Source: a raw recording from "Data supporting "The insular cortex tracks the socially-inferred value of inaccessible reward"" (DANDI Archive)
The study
Male mice learned that a cue predicts a chocolate milkshake reward. On separate days they got the cue with the reward out of reach while three, one or no other mice could get it; each session was followed by innocuous and painful stimuli. The authors ask how the insula represents a reward only others can reach, and whether exclusion changes responses to pain.

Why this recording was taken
It is one of many, not chosen for its content, from a three-mouse exclusion session. Awake wild-type male C57BL/6J mouse Cage19-M2, intermediate rank; anterior insular cortex, one-photon miniscope through a GRIN lens. GCaMP7f brightens when neurons are active. Left: fluorescence. Right: the same field as dF/F against each pixel's 25th percentile in this clip, -5.4% (black) to +85.6% (white). The clip covers 0 to 59.7 s in 200 frames, each averaging 3 raw frames, from 15.1 min into a 54 min recording. Cue times and scale are not recorded. The movie was stored motion-corrected and apparently spatially filtered, so dF/F is relative and dark halos may be artefacts; one-photon images include out-of-focus light.

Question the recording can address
Which parts of the field change in fluorescence during this minute, when, and are the changes shared or separate?

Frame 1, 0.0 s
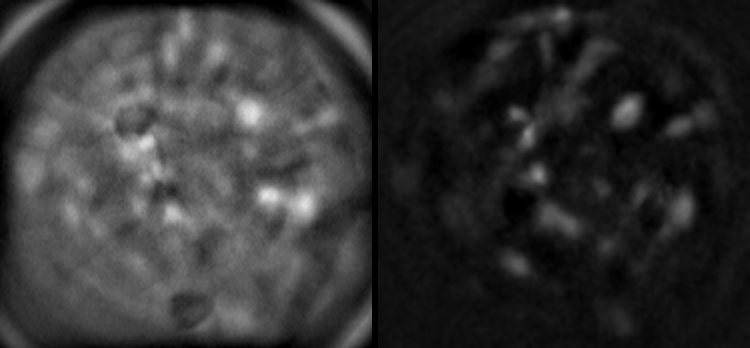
The anterior insula combines taste, visceral, pain and social signals, with excitatory pyramidal neurons and local inhibitory interneurons shaping which cells fire. When these neurons spike, calcium enters through voltage-gated channels and GCaMP7f brightens within tens to hundreds of milliseconds, then fades more slowly as calcium is pumped out and the sensor releases it. Each transient therefore reports a recent burst of spikes rather than single ones. The session asks how this population represents a milkshake only other mice can reach; with no cue times, this minute can show only which cells are active and whether they act together.

At the start, a sparse subset is already above its own baseline. One compact, soma-sized source in the upper right half of the field is most elevated, with smaller ones clustered beside a dark round structure, possibly a vessel, and others scattered below and to the right. Most of the tissue sits near baseline. Of two neighbouring bright sources on the right, the outer one is raised by about 30% in dF/F and the inner one by less than 20%, although both are equally bright, so more of the inner one's brightness probably reflects high resting calcium, more sensor or overlapping cells. Broader, fainter streaks above are probably out-of-focus cells or neuropil. One frame cannot tell whether these signals are rising or decaying.

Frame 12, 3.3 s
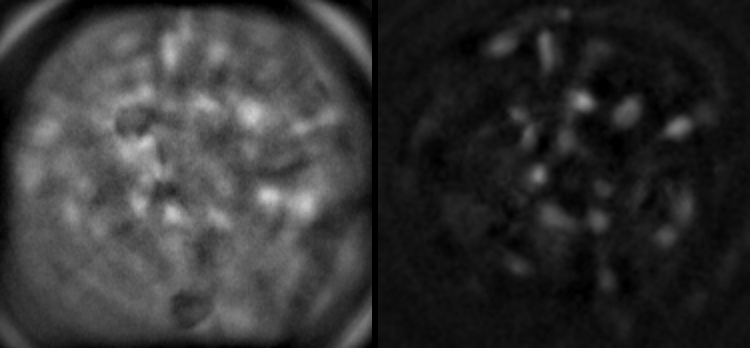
The active set is turning over cell by cell rather than rising as one population. The compact source that dominated at the start dims gradually over the 3.3 s, as do the outer member of the right-hand pair and a source at the lower left of the group, so their bursts probably began before the clip. Each loses only about a third of its elevation in this time, far slower than the half-decay of under 0.3 s that GCaMP7f can reach in fly visual neurons (PMC10060165). Because separate cells fade at a similar slow rate, slow clearance of calcium or slow release by the sensor is a more economical explanation than firing that tapers in every cell.

Other sources switch on at different times. One below centre rises by about 2 s and is already slipping back by 3.3 s; one above centre climbs in two steps from the start and is now among the most elevated. Sources near the right edge, at the top and below the right-hand pair strengthen mainly in the last second. A cell near the dark structures stays elevated, possibly through continued firing. The late onsets partly overlap, which could reflect shared input or chance.

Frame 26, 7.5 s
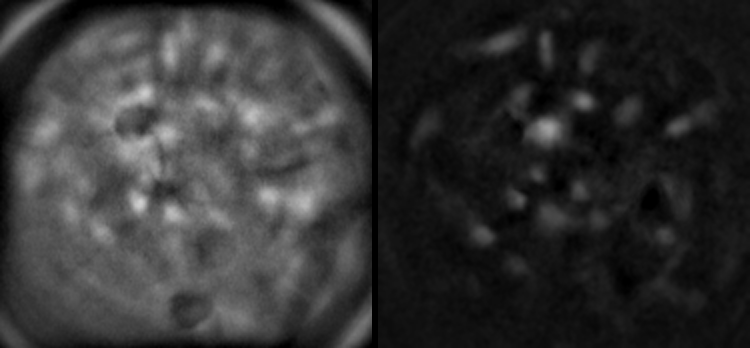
The active set keeps turning over, and the strongest new burst comes from a source just beside the dark round structure. A broad, dim signal gathers there by 4.8 s, then sharpens abruptly into a compact bright spot between 6.9 and 7.5 s. The diffuse phase probably mixes neuropil or overlapping cells, with one neuron then firing a stronger burst.

Other cells join separately: one beside the lower dark structure by 4.8 s, one at the left edge around 5.4 to 6 s, and one at the top and one at the lower left around 6.9 s. Meanwhile, the right-edge source and the one below the right-hand pair peak near 3.9 s and decline together, consistent with brief shared drive. The cell that had stayed elevated near the dark structures is also fading.

Both members of the right-hand pair keep fading in step, and the inner one's flank, facing the outer member, drops below baseline. Since baseline is this clip's 25th percentile, a cell at rest can read below zero. A slow return to rest after earlier firing therefore explains the dip without inhibition; a filtering halo may add to it, but the field is steady enough to exclude motion as the main cause.

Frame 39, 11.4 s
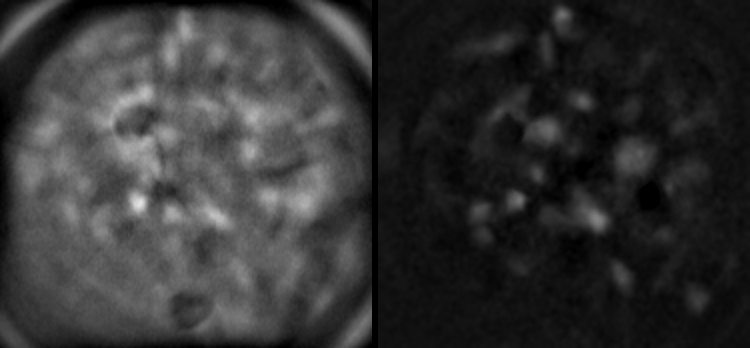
The insula now shows a second wave of recruitment while the earlier bursts wind down. The neuron beside the dark round structure peaks near 8.1 s and then dims over about 3 s, at the same slow pace as other fading cells, so its decline need not mean that it is still firing. Sources at the right edge, upper right and lower left also fade.

A lower-right source rises from about 8.4 s and peaks near 9.6 s, and the one beside the lower dark structure strengthens again by 10.2 s. From about 9.6 s to 11.4 s, four separated sources switch on or climb: one below centre, a broad one above the right-hand pair, one at the top edge and one at the lower right. Their clustered onsets hint at shared input, but most of the field stays quiet and chance remains possible. The broad source is probably a deeper cell or several overlapping ones.

The below-baseline patch lies on the flank of the inner pair member. It deepens and persists while that member and the outer one lose fluorescence together, as expected of cells settling to rest after earlier firing, so active inhibition need not be invoked.

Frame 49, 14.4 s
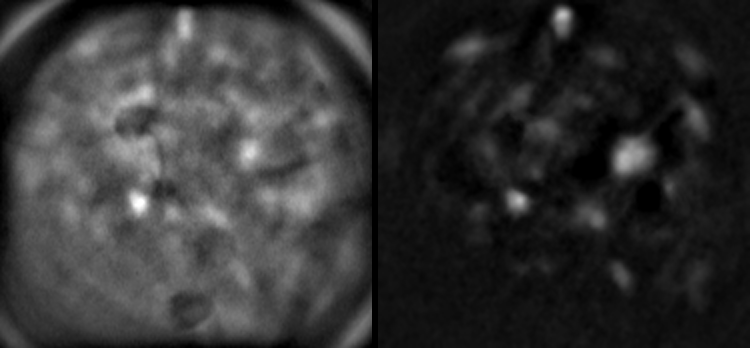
The insula's activity is concentrating in a few strongly firing sources. The broad source above the right-hand pair climbs for about 2 s, levels near 13.5 s and stays high; the top-edge source rises alongside it. GCaMP7f responds faster than this, so the ramps suggest calcium accumulating over sustained spiking. Their overlap is compatible with shared drive, but two sources could coincide by chance. A compact bright core now stands out in raw fluorescence within the broad source, making one strongly active neuron plus scattered light or neighbours more likely.

Other sources follow their own timing: one at the upper left strengthens gradually, and two near the upper right edge emerge after about 12.9 s. The cell beside the lower dark structure fades, then jumps between 13.8 and 14.4 s, indicating a fresh burst. Sources below centre and beside the dark round structure decline.

Below-baseline zones deepen around the broad source as it brightens, so they are probably filtering halos; neighbouring inhibition cannot be inferred.

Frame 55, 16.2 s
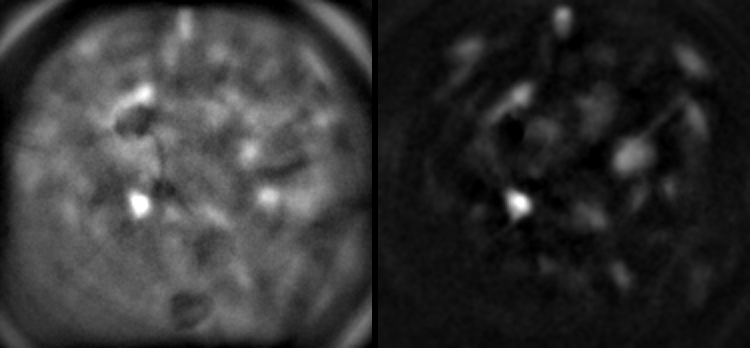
The insula's strongest activity passes from the broad source above the right-hand pair to the cell beside the lower dark structure. That cell keeps climbing after its jump near 14.4 s and reaches the display limit by 16.2 s, so its calcium is probably accumulating through several spikes. The broad source and the top-edge source dim gradually over the same period, at the slow pace common to fading cells here. An elongated source on the rim of the dark round structure ramps up, an upper-right edge source strengthens, and a diffuse patch above centre emerges after about 15.3 s; the patch is probably out-of-focus cells or neuropil.

The inner member of the right-hand pair now fires a burst of its own. From about 14.7 s it rises as a compact bright spot, gains more than a third of its raw fluorescence by 16.2 s and stands nearly 20% above baseline, while the outer member keeps fading. The earlier dip therefore looks like this cell at rest between bursts. A halo explains it less well, because the recovery begins while the broad source is still raised.

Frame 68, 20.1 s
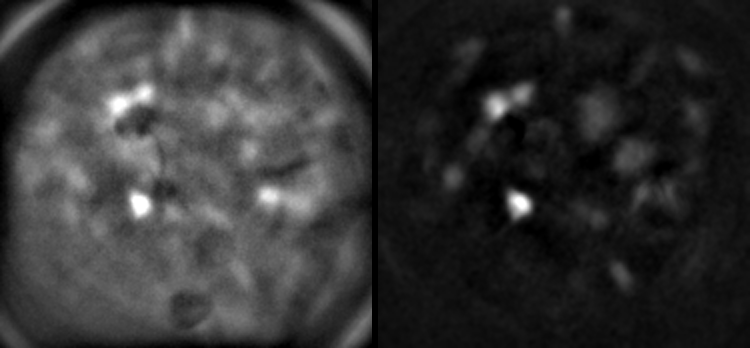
The insula's activity is shifting between neighbouring cells on the rim of the dark round structure while one neuron stays strongly elevated. The elongated source there separates into two compact spots: the second appears at the lower-left end around 18 to 18.9 s and is the stronger by 20.1 s, as the first dims. I therefore revise my reading of one elongated source; at least two adjacent neurons with different timing are more likely. Another cell further toward the left edge switches on at about the same time, so the two may share input, though one near-coincidence is weak evidence.

The cell beside the lower dark structure has stayed bright for about 4 s. Other cells here also take several seconds to fade, and its core is clipped at the display limit, so the movie cannot show whether it is still spiking or only clearing calcium. The inner member of the right-hand pair completes its burst near 18 s and begins to fade. The diffuse patch above centre also peaks near 18 s and then eases, while the broad source and the top and upper-right edge sources keep fading.

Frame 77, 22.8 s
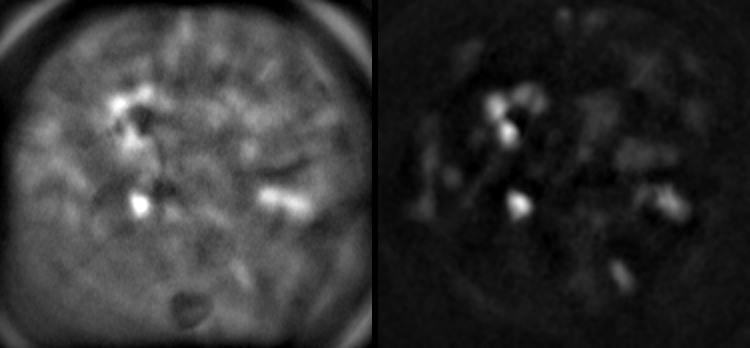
The insula recruits another small, scattered group while the neuron beside the lower dark structure slowly winds down. Between about 20.1 and 21 s, a left-edge source, the lower-right source, a source lying between the members of the right-hand pair and a new source on the lower-left rim of the dark round structure all rise. Near-simultaneous onsets in four separated places could reflect brief shared input, but chance remains possible and most of the field stays quiet. The source in the pair is centred about a cell's width inward of the outer member, so it is probably another neuron.

Their later courses diverge. The rim source keeps climbing to 22.8 s, probably through sustained spiking, whereas the source within the pair levels off by about 21.9 s. The lower-right source peaks near 21 s and declines, and the left-edge source fades after about 22 s. Another rim signal emerges beside the upper-right spot, so at least four sources with different timing now surround that structure.

Above the pair, signal appears beside the fading broad source by 22.8 s, replacing a below-baseline patch. A halo could have masked its start.

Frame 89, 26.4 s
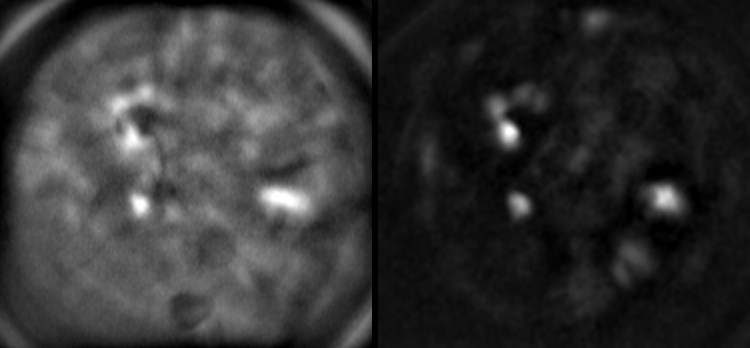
The insula's strongest activity moves to the lower-left rim neuron and then, in addition, to the right-hand pair. The rim neuron climbs to its highest level around 24.6 s and is only starting to ease by 26.4 s; a rise lasting about 4 s points to spiking sustained over seconds. Its rim neighbours and the cell beside the lower dark structure fade meanwhile, so adjacency on the rim does not mean shared timing.

The signal within the right-hand pair weakens slightly until about 24 s, then climbs from 24.6 s as its peak shifts further inward and raw fluorescence fills the gap between the members. Another cell nearer the inner member, overlapping the one that rose near 21 s, is more likely than a single neuron. The dark rim that forms around it is probably a halo.

From 25.2 s a broad patch emerges beside the fading lower-right source, probably a separate, deeper cell. A second top-edge source, clearly apart from the one active near 13 s, climbs from about 22 s and peaks near 25 s. These onsets are staggered, with little sign of one common drive.

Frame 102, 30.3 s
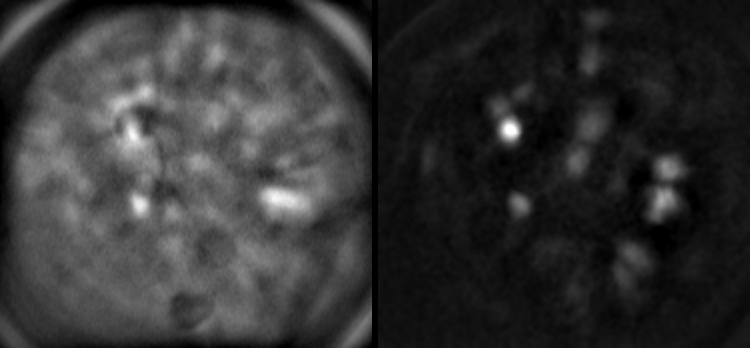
The insula recruits another staggered group, including a neuron that overlaps the lower-left rim neuron. The rim neuron dims slowly until about 29 s, then the site brightens to its highest level of this interval by 30.3 s. The added light is centred most of a cell's width away from the earlier rise, further inside the dark round structure. A second neuron lying over or within that structure is therefore more likely than a second burst from the first one.

Above the right-hand pair, a source is faintly visible by about 28 s and climbs steadily to 30.3 s, partly filling the dark strip there in raw fluorescence. The pair itself holds until about 28 s and then eases, so the two have separate timing. Its signal also gains a lower lobe, which supports overlapping light from more than one cell.

A central source ramps gradually through the interval, a source below the top-edge one appears by 29.1 s, and a broader patch above the central source follows at 29.7 to 30.3 s. The late onsets cluster loosely, hinting at shared input, but the cells beside the dark structures keep fading, so the drive is not field-wide.

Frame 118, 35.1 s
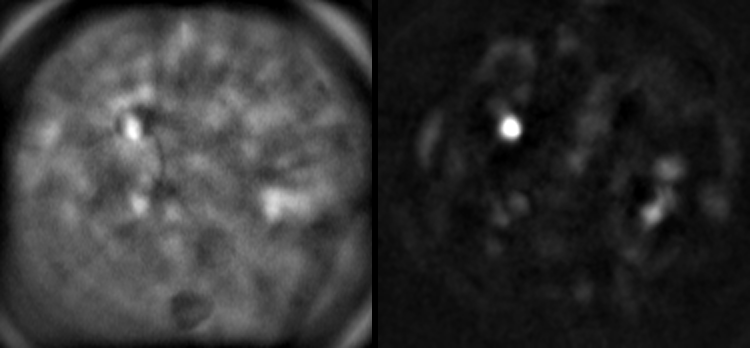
The insula's activity is narrowing: most of the cells recruited near 30 s wind down, while the neuron inside the dark round structure fires again. Its raw fluorescence peaks near 31.2 s, eases until about 33.3 s and climbs to a higher peak at 35.1 s, and both rises are centred at the same place within the structure. Its calcium is therefore renewed by at least two bursts from what is probably one cell, distinct from the rim neuron that led before.

The broad central patch and the source above the right-hand pair both peak near 31.2 s and then fade, while the central source below the patch is already declining. A diffuse patch below centre comes and goes between about 31 and 33 s. Within the right-hand pair, the outer part dims while the inner lower lobe strengthens in steps until about 34 s, further evidence for separately active cells.

New, weaker signals arise at the left edge from about 31.8 s, at the right edge from 34.2 s, and beside the fading cell at the lower dark structure. An arc above the dark round structure first appears on one side near 33.6 s, then extends; several out-of-focus cells or neuropil are more likely than one soma.

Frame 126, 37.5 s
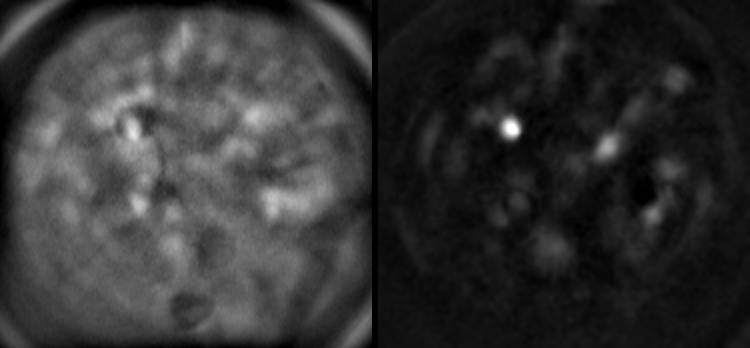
The insula recruits a new group on the right while the neuron inside the dark round structure begins to ease. A source right of centre first stands out near 36.3 s and climbs through 37.5 s, separate from the weaker central source beside it; a ramp over about a second suggests several spikes accumulating calcium. An upper-right edge source and a broad patch below centre also strengthen, the first from about 35 s, and the patch is probably out-of-focus cells or neuropil. These overlapping rises are compatible with shared input, though few sources take part.

From about 36.3 s an elongated signal replaces a below-baseline zone above the new source. It lies where the compact source that dominated the start of the clip had faded, so probably the same neuron is beginning a new burst.

The neuron inside the dark structure dims in raw fluorescence, though dF/F stays near the display limit, and the arc fades. The dark patch on the inner member of the right-hand pair deepens while the pair weakens. That member has been fading slowly since its burst near 18 s, so it has probably returned to rest; the movie gives no sign of inhibition.

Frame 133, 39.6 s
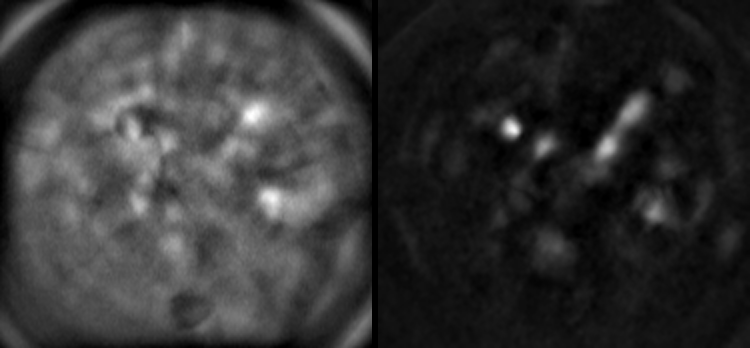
The insula's activity is shifting to cells right of centre as the neuron inside the dark round structure winds down. That neuron dims and shrinks in dF/F after about 38.4 s at the slow pace of other fading cells, so its bursts have probably ended. The source right of centre peaks near 38.4 to 39 s and then eases, while the elongated signal above it keeps climbing to 39.6 s. Their different timing argues for separate cells, with the bridge between them probably overlapping light or neuropil. A compact bright core now stands out in raw fluorescence within the elongated signal, so one strongly active neuron is likely.

The inner member of the right-hand pair fires again: its below-baseline patch fills between 37.8 and 38.4 s, and its raw fluorescence then climbs by about a quarter by 39.6 s. A second abrupt rise from a slowly reached low point fits a cell that bursts and rests, rather than one that pauses. The lower lobe begins to climb just after it, from about 39 s. Separately, a source between the dark round structure and the right-of-centre neurons appears at 38.4 s and ramps up, while the upper-right edge source fades.

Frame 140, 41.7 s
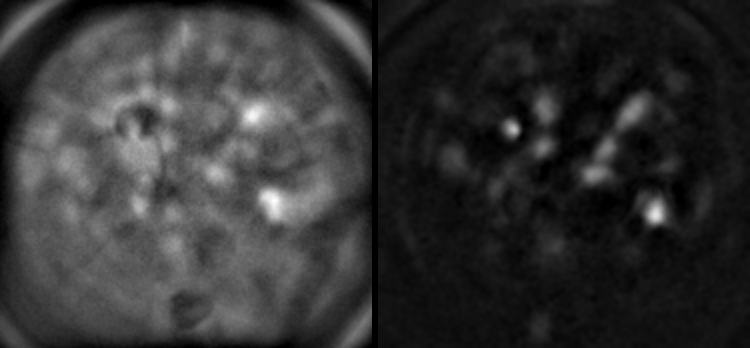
The insula's strongest activity passes from the neuron inside the dark round structure to the lower lobe beside the right-hand pair's inner member. The lobe climbs steadily through the interval and ends as the most elevated source, which suggests continued spiking. The added light is centred more than a cell's width below the inner member, and raw fluorescence extends downward there, so the lobe is probably a second neuron beneath the usually bright inner one.

Just below the source right of centre, another emerges from about 39.9 s and sharpens into a compact raw spot by 41.7 s while its neighbour fades, so they are probably separate cells. A further source above the one between the dark structure and the right-of-centre neurons rises from about 40.5 s, and one near the left edge begins a weak rise. Their similar onset could mean shared input or chance. The neuron in the dark structure and the patch below centre dim gradually, and the elongated source joins them after peaking near 40.2 s, all at the slow pace seen throughout.

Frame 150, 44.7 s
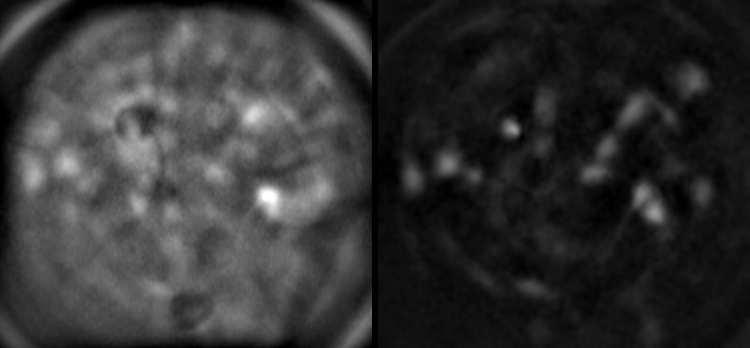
The insula's activity passes between two adjacent cells at the inner side of the right-hand pair while a group near the left edge is recruited. The lower lobe holds until about 42.3 s, then fades; the inner member above it climbs clearly from about 42.6 s and nearly matches it by 44.7 s. Their opposite courses, a dim gap in dF/F and two separate places of brightening support two neighbouring neurons. The field drifts by only a few hundredths of a cell's width, which could change these signals by a few per cent at most, so motion does not explain the exchange. The thin line beside the upper cell is too faint to call a dendrite.

On the left, one source rises by 42.3 s, a small neighbour joins at 42.6 s and an outermost one ramps from about 43 s, the first and last brightening in raw fluorescence too. This stagger suggests sequential recruitment or different integration of shared input. From about 43 s a source also climbs beyond the right-hand pair, about two cell widths from its original outer member and therefore another cell, as does an upper-right edge source. The cells right of centre and beside the dark round structure keep fading.

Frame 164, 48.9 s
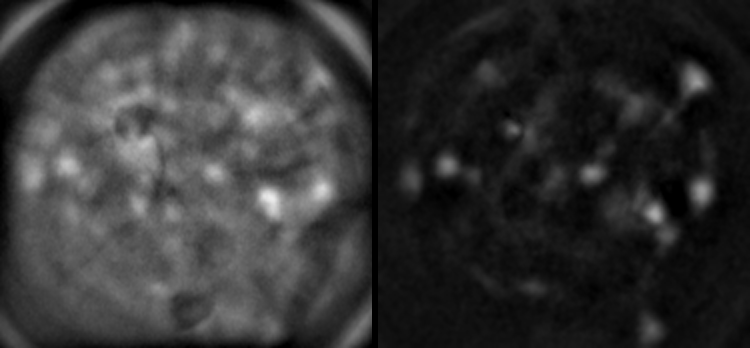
The insula recruits a widely scattered group in steps rather than as one volley. The upper-right edge source and one at the bottom edge have been climbing since about 43 to 44 s; near 45 s they are joined within about 0.3 s by the lower source right of centre, the lower lobe of the right-hand pair and one at the upper left. The left-hand source that began earlier rises steeply too and peaks near 45.9 s. The close trio could share input, but cells this active produce groups of that size by chance. The rises are far larger than the field's slight drift could cause, and several are compact in raw fluorescence.

Their later courses differ. The lower lobe, the source right of centre and the upper-left source peak by about 46.8 s and fade, while the upper-right source stays high. The source beyond the right-hand pair climbs until about 48.3 s, suggesting continued spiking; the original outer member beside it sits dark near its resting level, perhaps deepened by a halo.

The inner pair member fades slowly while the lower lobe rises, as expected of two neighbouring cells. By 48.9 s, weak signals emerge below and beside this pair member.

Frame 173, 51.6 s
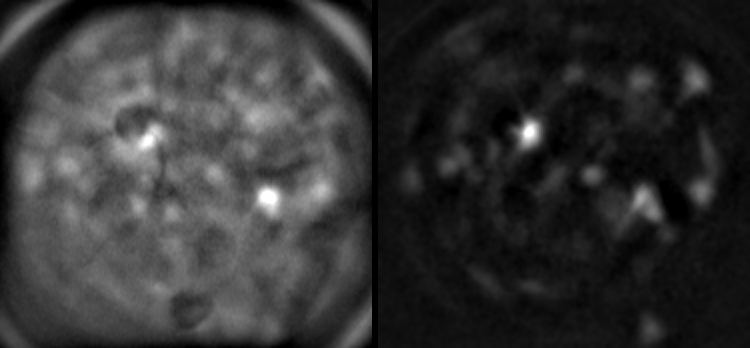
The insula narrows from its scattered recruitment to one strong burst on the lower-right rim of the dark round structure. A faint, elongated signal there starts to strengthen near 50.4 s and becomes a compact bright core in both raw fluorescence and dF/F by 51.6 s. A ramp over about a second suggests repeated spikes accumulating calcium in one neuron, with neuropil or neighbours probably contributing the early haze. The adjacent weak rim signal is lost as a dark zone forms, which may be halo, so inhibition of a neighbour cannot be inferred.

The cells right of centre, on the left and beyond the right-hand pair fade at the usual slow pace. Two weaker sources near the top appear by 51.0 to 51.6 s, loosely alongside the burst.

The inner pair member fires again from about 49 s, brightening into a rounder raw spot while the lower lobe goes on fading, so their overlapping light forms an inverted V in dF/F. The opposite courses again fit two neighbouring neurons. Arcs that strengthen at the field's edge brighten more than the field's slight drift could cause; they are probably peripheral cells or neuropil blurred by the lens, as GRIN lenses do away from their centre (PMC12048154).

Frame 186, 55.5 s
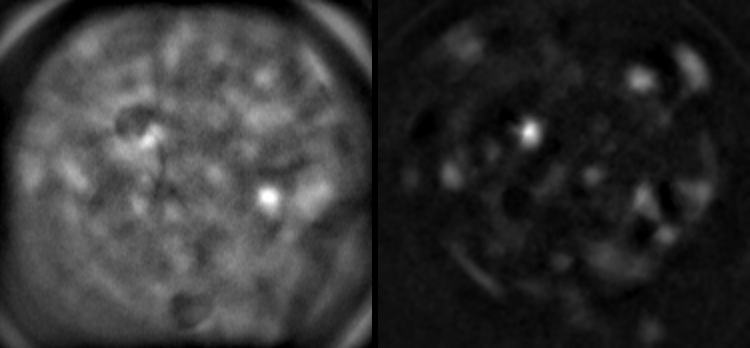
The insula keeps one neuron strongly elevated while another near the top right fires a fresh burst. The lower-right rim neuron of the dark round structure peaks near 52.2 s and then dims slowly, staying the most elevated source; since other cells fade as slowly, this need not mean that it is still spiking. The top-right source first fades until about 53.4 s, then jumps by 54.3 s and becomes compact in raw fluorescence too, indicating renewed spiking in one cell. The other top source fades without rebounding, so their earlier coincidence did not last.

At the upper-right edge, activity changes hands: the source raised since about 43 s fades while one more than a cell's width away, where a cell was active near 16 s, climbs to a peak near 54.6 s. Its steepest rise accompanies the top-right jump, which may reflect shared drive.

A compact source below centre takes a first small step near 52 s, and a small source below the inner pair member emerges by 52.8 s as that member and its lower neighbour fade. The original outer pair member recovers slightly after about 53 s, and from 54.9 s a diffuse patch appears below the pair, probably from out-of-focus cells or neuropil.

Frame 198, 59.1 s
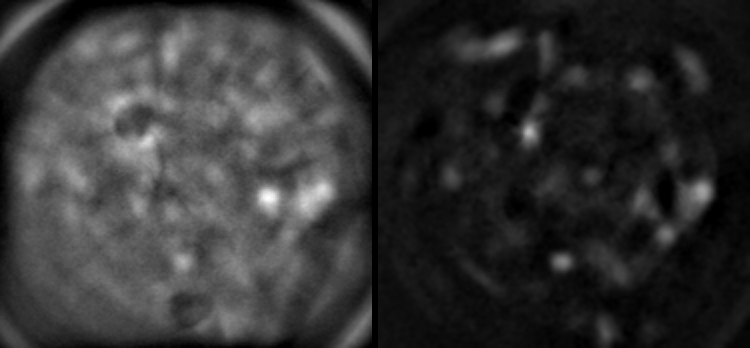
The insula ends the minute with another staggered recruitment as its strongest neuron winds down. The lower-right rim neuron of the dark round structure fades steadily, as do the top-right and upper-right edge sources, at the slow pace seen all along. A compact source below centre rises between about 55.8 and 56.7 s, in raw fluorescence too, then slowly eases. Sources at the top and bottom edges strengthen over about the same second, so shared input is possible, though chance could also align them.

A second lobe at the upper left ramps from about 56 s to a bright streak. The source beyond the right-hand pair climbs from about 57 s to a bright compact core, probably through sustained spiking, and the pair's original outer member beside it brightens as well. Two small signals on the upper rim of the dark round structure emerge in turn, at about 57 and 58.5 s; both brighten in raw fluorescence, so they are probably cells rather than halo.

Across the minute, activity passes mostly between small, partly overlapping groups. Without cue times, none can be tied to the inaccessible reward.

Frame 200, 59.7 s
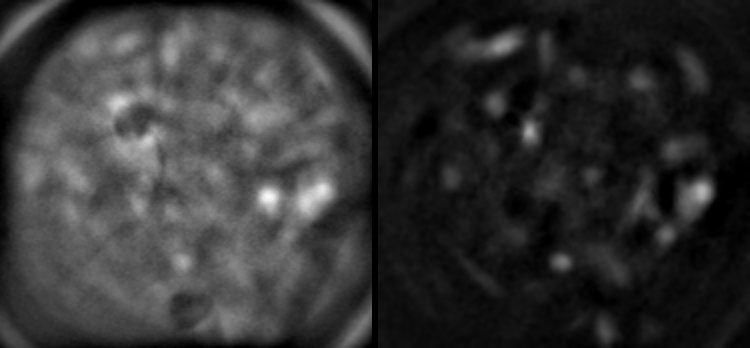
The insula has one more small recruitment under way as the clip ends, so these last bursts are caught only while rising. A source on the upper-left rim of the dark round structure, climbing since about 58.5 s, gains further in dF/F and raw fluorescence between 59.1 and 59.7 s, while the signal across from it fades. A halo or deepening of the structure would not easily produce such opposite changes. The source sits where a rim cell fired strongly near 20 s, so renewed spiking in that cell is likely.

Above the right-hand pair, a weak patch climbs over the same second and broadens toward the field's edge, probably from deeper or overlapping cells. The shared timing could mean common input, but two sources are weak evidence. The source beyond the pair's original outer member is still climbing and is the most elevated in the field, consistent with continued spiking. The lower-right rim neuron and the source below centre ease slightly, as after earlier bursts.

